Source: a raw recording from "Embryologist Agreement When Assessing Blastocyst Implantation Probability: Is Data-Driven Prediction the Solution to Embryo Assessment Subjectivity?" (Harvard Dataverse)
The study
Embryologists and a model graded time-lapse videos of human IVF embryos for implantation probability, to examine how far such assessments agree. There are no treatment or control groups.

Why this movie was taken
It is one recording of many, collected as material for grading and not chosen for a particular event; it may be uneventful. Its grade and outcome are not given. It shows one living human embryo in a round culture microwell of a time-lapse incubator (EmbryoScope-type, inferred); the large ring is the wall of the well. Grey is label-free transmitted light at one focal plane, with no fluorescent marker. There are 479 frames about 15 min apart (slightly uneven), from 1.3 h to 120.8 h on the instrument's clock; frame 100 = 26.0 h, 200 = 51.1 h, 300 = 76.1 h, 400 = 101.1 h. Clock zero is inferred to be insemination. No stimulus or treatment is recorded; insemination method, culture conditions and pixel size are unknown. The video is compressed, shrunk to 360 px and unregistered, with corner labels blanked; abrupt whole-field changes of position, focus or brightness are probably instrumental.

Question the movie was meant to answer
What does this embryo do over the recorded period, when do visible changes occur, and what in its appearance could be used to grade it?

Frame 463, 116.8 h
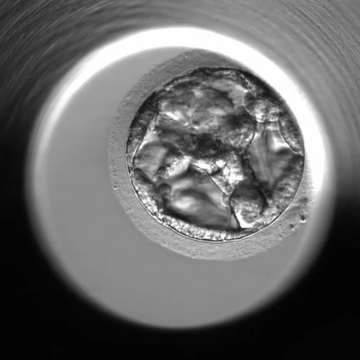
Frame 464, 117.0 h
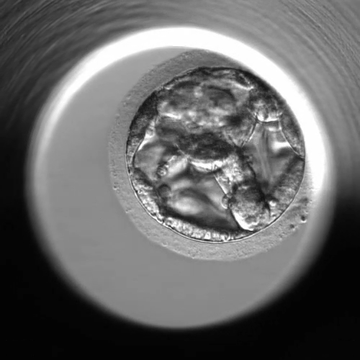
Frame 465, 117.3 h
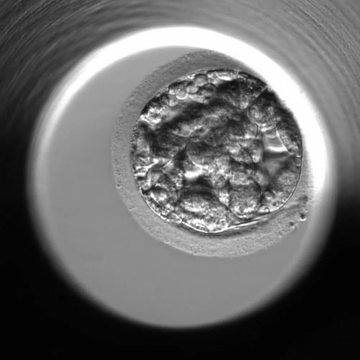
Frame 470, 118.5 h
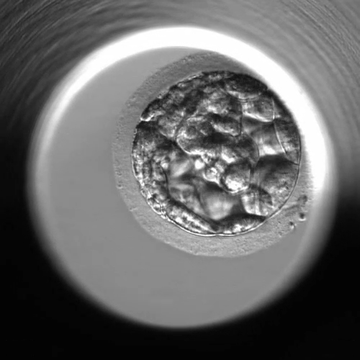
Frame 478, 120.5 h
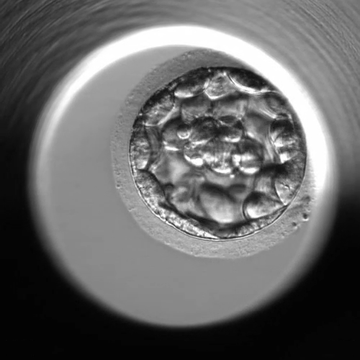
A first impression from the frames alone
Collapse is uneven: the right-hand space survives while the lower and left spaces nearly vanish. Seen: from 117.0 to 117.3 h the lower space becomes a small pocket and the left fills with cells, but the right-hand space stays open with its bright fold and taut border. Thin borders still divide the spaces at 118.5 h. Inference: the compartments may drain at different rates through narrow connections, or be partly sealed from each other, so collapse may be a regional leak and not failure of one common cavity. This weakens the summary's simple shared-seal reading.

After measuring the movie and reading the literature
Embryo's fluid spaces appear to shrink unevenly
When this one early human embryo suddenly lost fluid, the pocket on its right shrank by over half and the lower and left ones appeared to shrink still more, but a single flat picture cannot show whether the pockets were sealed from one another or merely squeezed differently.

The tests that would decide the mechanism, namely other focal planes, a tracer and blinded tracing, cannot be run here. What follows is one contraction in one embryo, seen in one plane.

Between 117.0 and 117.3 h this early blastocyst contracts within one frame interval. Pixel change over the embryo jumps to 42.0 against a usual 15.4, while the well moves about 1 px and zona debris keeps its place and nearly its sharpness. The change is in the embryo, not the instrument.

Seen: the pockets shrink unevenly, but less cleanly than first described. The right-hand space keeps about 41% of its traced area, the lower about 13%, and the left is not seen. With the same border rule before and after, right exceeds lower in 3 of 3 tracings (strict 32% v 8%, generous 47% v 22%). A deliberately hostile, inconsistent rule reverses this (18% v 43%), so the ranking rests on consistent judgement of blurred borders. Patch matching, free of tracing, shows that right-hand structure persists (0.59) while lower and left do not (0.19, 0.18), though it does not measure fluid. The right space is not spared, and the lower is back to 63% by 118.5 h.

Also seen: lower trophectoderm thickens and pulls away from the zona, leaving a gap at lower right, whereas the right wall stays close to the zona. Thickening cells would close narrow pockets first (inference). In OPHM_1488 a blastocyst with one open cavity also retracts on one side, so one-sidedness needs no partition; but this is 1 of 3 movies, the other two contracting more evenly. All three contract, none with separate pockets, so the specific claim could not be repeated.

Untested: separate drainage. A bridge of cells lies between right and lower spaces beforehand, and the greatest loss is beside the most retracted wall, but neither shows where fluid left. Fluid later looks continuous round the central mass, though after remodelling. The right space regains area within 15 minutes, as tissue movement or redistribution would allow.

Imaging a single section could itself produce much of the unevenness: cells rolling into the plane would hide one pocket and not another. Image compression and shrinking blur borders but do not explain the sudden change.

The nearest paper opened, PMC6993169, describes collapse and contraction from whole-embryo surface; PMC11247853 and PMC10546075 likewise leave the mechanism open. PMC8445475 argues that such early spaces communicate. What remains new is unequal shrinkage of pockets in one embryo, not found in a limited search; the source paper could not be read.

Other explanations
(1) Regional leak with slowly communicating or partly sealed compartments. For: the lower space, beside the most retracted wall, lost the most under same-rule tracing; cell bridge between lower and right at 460-464. Against: right also lost half to two thirds in the same frame; hostile tracing reverses the ranking; wall retraction may be a result, not the leak site; no tracer. About 17%.
(2) Optical-section effect as the main cause: cells roll into or out of the plane, so areas do not follow volumes. For: central mass loses its match (0.34), cells enter the plane, rapid rebound, rank sensitive to borders. Against: right facet and zona stay registered. About 19%, and a likely contributor to any explanation.
(3) Instrument jump, focus or splice: contradicted by well, brightness and zona. Under 2%.

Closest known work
Nearest opened: PMC6993169 (passages read), EmbryoScope study of human blastocysts, collapse (>=50% volume loss) versus contraction (<50%) from the whole-embryo surface. Same: abrupt shrinkage and re-expansion. Differs: no comparison between pockets in the passages read. Left as new: only the unequal shrinkage of pockets within one contracting embryo, n = 1.
PMC11247853 (passages read): AI cavity area at collapse, also before full blastocyst; one cavity area per embryo in the passages read.
PMC10546075 (passages read): review; mechanism unclear, proposed trophectoderm pump or junction defects; no regional leak in the passages read.
PMC8445475 (passages read): theory, citing mouse work, of many basolateral lumens communicating through intercellular space and merging into one cavity. Same: several spaces before one. Differs: micrometre lumens, no collapse of large pockets; argues against strict sealing.
PMC9366165 (abstract only): cytoplasmic strings in human blastocysts, a possible identity for the thin lines.

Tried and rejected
Low-texture fluid segmentation and automatic boundary detection failed on visible structures and were dropped. Instrument causes tested and rejected. Hostile retracing reversed the ranking; same-rule strict and generous retracing kept it. Searches for multiple or compartmentalised cavities and asymmetric collapse in human blastocysts gave no direct match in a limited open corpus; a check was irrelevant.

